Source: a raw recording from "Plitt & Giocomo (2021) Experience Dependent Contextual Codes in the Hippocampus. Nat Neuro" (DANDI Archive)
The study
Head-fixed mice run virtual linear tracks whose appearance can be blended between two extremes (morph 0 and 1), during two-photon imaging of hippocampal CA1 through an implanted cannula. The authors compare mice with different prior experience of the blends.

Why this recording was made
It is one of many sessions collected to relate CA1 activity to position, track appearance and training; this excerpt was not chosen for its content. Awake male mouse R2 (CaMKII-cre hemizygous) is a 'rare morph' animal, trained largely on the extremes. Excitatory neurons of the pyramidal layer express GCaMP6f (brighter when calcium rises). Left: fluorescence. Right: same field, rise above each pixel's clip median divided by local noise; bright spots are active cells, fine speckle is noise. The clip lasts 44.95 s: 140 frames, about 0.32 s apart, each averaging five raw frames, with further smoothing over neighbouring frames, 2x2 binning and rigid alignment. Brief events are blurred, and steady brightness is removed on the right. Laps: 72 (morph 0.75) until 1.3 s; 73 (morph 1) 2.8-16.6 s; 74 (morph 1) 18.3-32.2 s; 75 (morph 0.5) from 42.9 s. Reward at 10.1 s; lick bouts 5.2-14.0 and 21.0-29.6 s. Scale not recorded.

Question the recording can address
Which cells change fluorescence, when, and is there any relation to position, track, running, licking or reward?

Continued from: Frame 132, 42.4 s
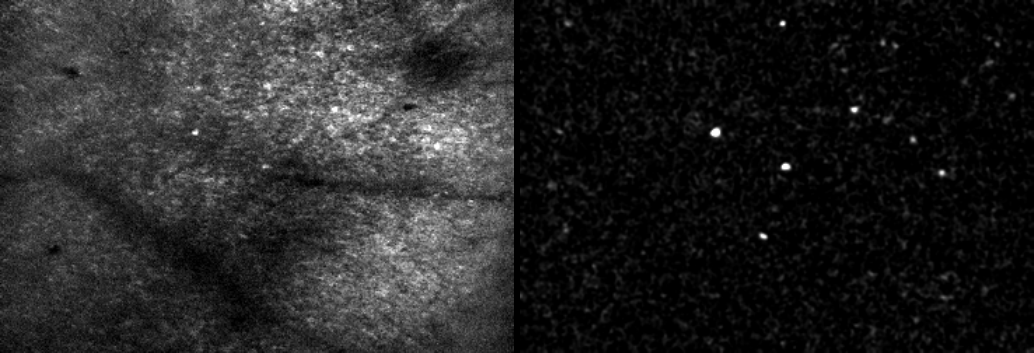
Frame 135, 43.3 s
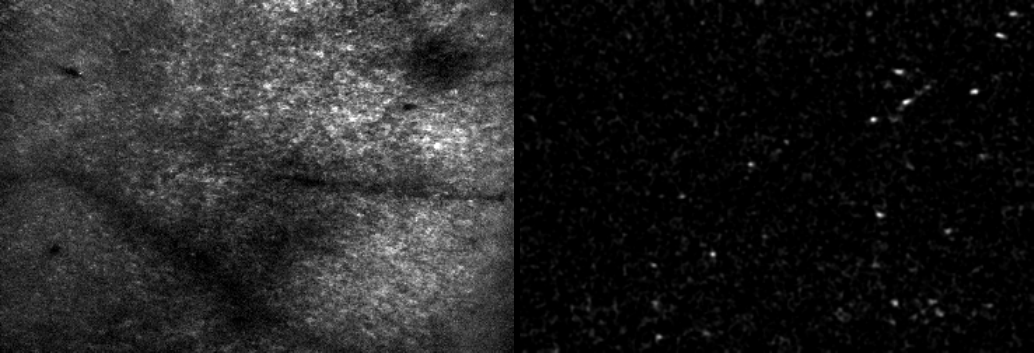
CA1 pyramidal cells shut down the strong between-lap group as lap 75 begins at 42.9 s, and only weaker signals replace it. The top cell is almost gone by 42.7 s, before the track appears. The left-of-centre, central and lower central cells stay strong until then, dim together at 43.0 s and are essentially dark by 43.3 s, the lower one fading last. This is quick enough for firing to have stopped around lap onset and calcium to have been cleared, and it fits cells tied to the between-lap context. Laps 73 and 74 also began with a handover. The mouse keeps running at about 65 cm/s across the change, so a stop or start does not explain it.

An upper-right cell appears at 43.0 s, beside but separate from one fading at 42.7 s, and several small signals surround it by 43.3 s. Some are streaky, including one beside a small vessel, so tissue movement may contribute and not all are secure as cells. The cells that opened laps 73 and 74 are not yet among the strong signals, but this is too early to show how CA1 treats the intermediate morph 0.5 track. No licking occurs here.

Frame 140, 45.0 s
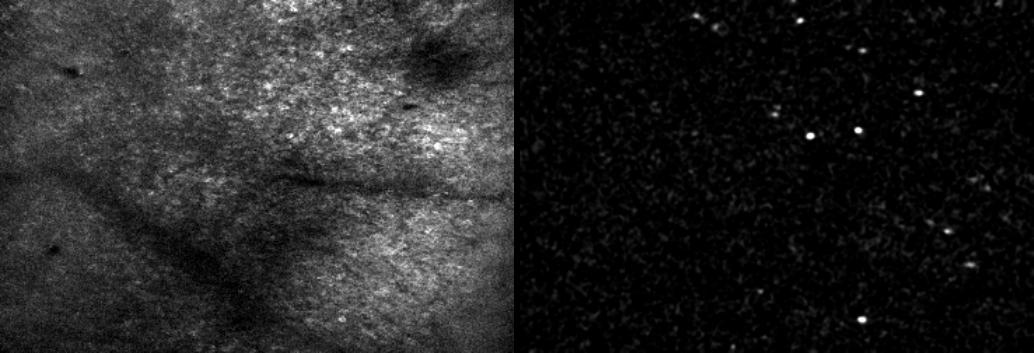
CA1 pyramidal cells recruit a new set over the first second or so of lap 75, then begin to thin it out. The signal beside the small vessel becomes compact and strong at 43.7 s, so it is more likely a cell than movement. Its upper neighbour follows, and by 44.0 s two central cells, a top cell and several lower ones are also bright. The vessel-side cell and a close lower pair are nearly gone by 44.6 s, while the neighbour, the central cells and a bottom cell last to 45.0 s, although smoothing near the clip's end may exaggerate that persistence.

These are not the cells that opened laps 73 and 74. Over the matching 40-140 cm, activity across cells on those two morph 1 laps is well correlated (about 0.67), whereas lap 75 correlates with neither (about zero). The mouse runs at a similar pace, about 70 cm/s, and is not licking, so running alone would not select different cells. Staggered early-track firing by a different set is what remapping would look like, with the morph 0.5 track called up as a different map from morph 1. It is only one partial lap, so drift or lap-to-lap variation cannot be excluded, and no morph 0 lap is here to compare.

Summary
CA1 pyramidal cells fire sparsely, and the active set keeps changing. When a cell fires, calcium enters and GCaMP6f brightens, then dims as calcium is cleared, so signals trail the spikes. At most moments only a handful to about a dozen cells stand out. The relay ran through lap 73 (2.8-16.6 s) and lap 74 (18.3-32.2 s), and continued between laps. Many cells stayed bright for about a second or less; some lasted two seconds or more, mostly where the mouse moved slowly.

Much of the early relay repeats. Cells that opened lap 73 fired again on lap 74 in nearly the same order and at nearly the same places. Activity thinned near 12.6 s with the mouse stopped after reward, near 26.5 s as it crept at about 8 cm/s without reward, and near 38.5 s between laps while it ran. A between-lap group built up from 40.7 s, went dark around lap 75's onset (42.7-43.3 s), and was replaced by cells that had not opened the morph 1 laps.

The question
The movie answers much of this. Of the cells active on both morph 1 laps, about nine in ten peak within 40 cm of the same place, against about two in ten when cells are shuffled. One upper cell marks the end of laps 72, 73 and 74 (1.3, 16.5 and 32.0 s). This is clear position-related firing, although elapsed time runs nearly in step with position over the early track. Repetition is incomplete: 16 of 36 strong lap 73 cells return in the first 300 cm, but only 5 of 40 beyond it, where stopping, licking and reward differed between laps.

Licking alone does not explain which cells fire, because the set changes within both bouts and cells rise before lick onset. Reward brings no population-wide flash. One cell is bright just after it (11.0 s) and stays dark at the same place on unrewarded lap 74, which suggests a reward or stopping response, but a single reward cannot establish it. A left-hand cell active around reward returns near the same place without it (10.3 and 25.2 s). Early activity on lap 75 (morph 0.5) is uncorrelated with that on the morph 1 laps, which are well correlated with each other.

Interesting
1. The switch on lap 75 looks like remapping: correlation over 40-140 cm is about 0.67 between the morph 1 laps and about zero with morph 0.5. Another clip of this mouse shows the same contrast between morph 1 and morph 0 laps. I am fairly confident that the cells differ, but less that the morph is the cause from one partial lap. Comparing many morph 0.5 laps with both extremes would show whether this mouse treats the blend as morph 0, as morph 1 or as a place of its own.

2. The on-track lulls coincide with stopping or creeping, but the between-lap lull (38.5 s) occurs at about 66 cm/s. Aligning population activity to speed over many laps would separate immobility from a lack of changing cues.

3. During steady running between laps, some cells fire repeatedly. A top cell peaks near 36.2, 38.8 and 40.7 s, and a lower-right cell is active from 34.6 s and again at 40.7 s. Replay at rest does not fit. Partly recurring firing tied to time or distance is possible, but I am unsure. Registering these cells over many gaps of different length would test it.

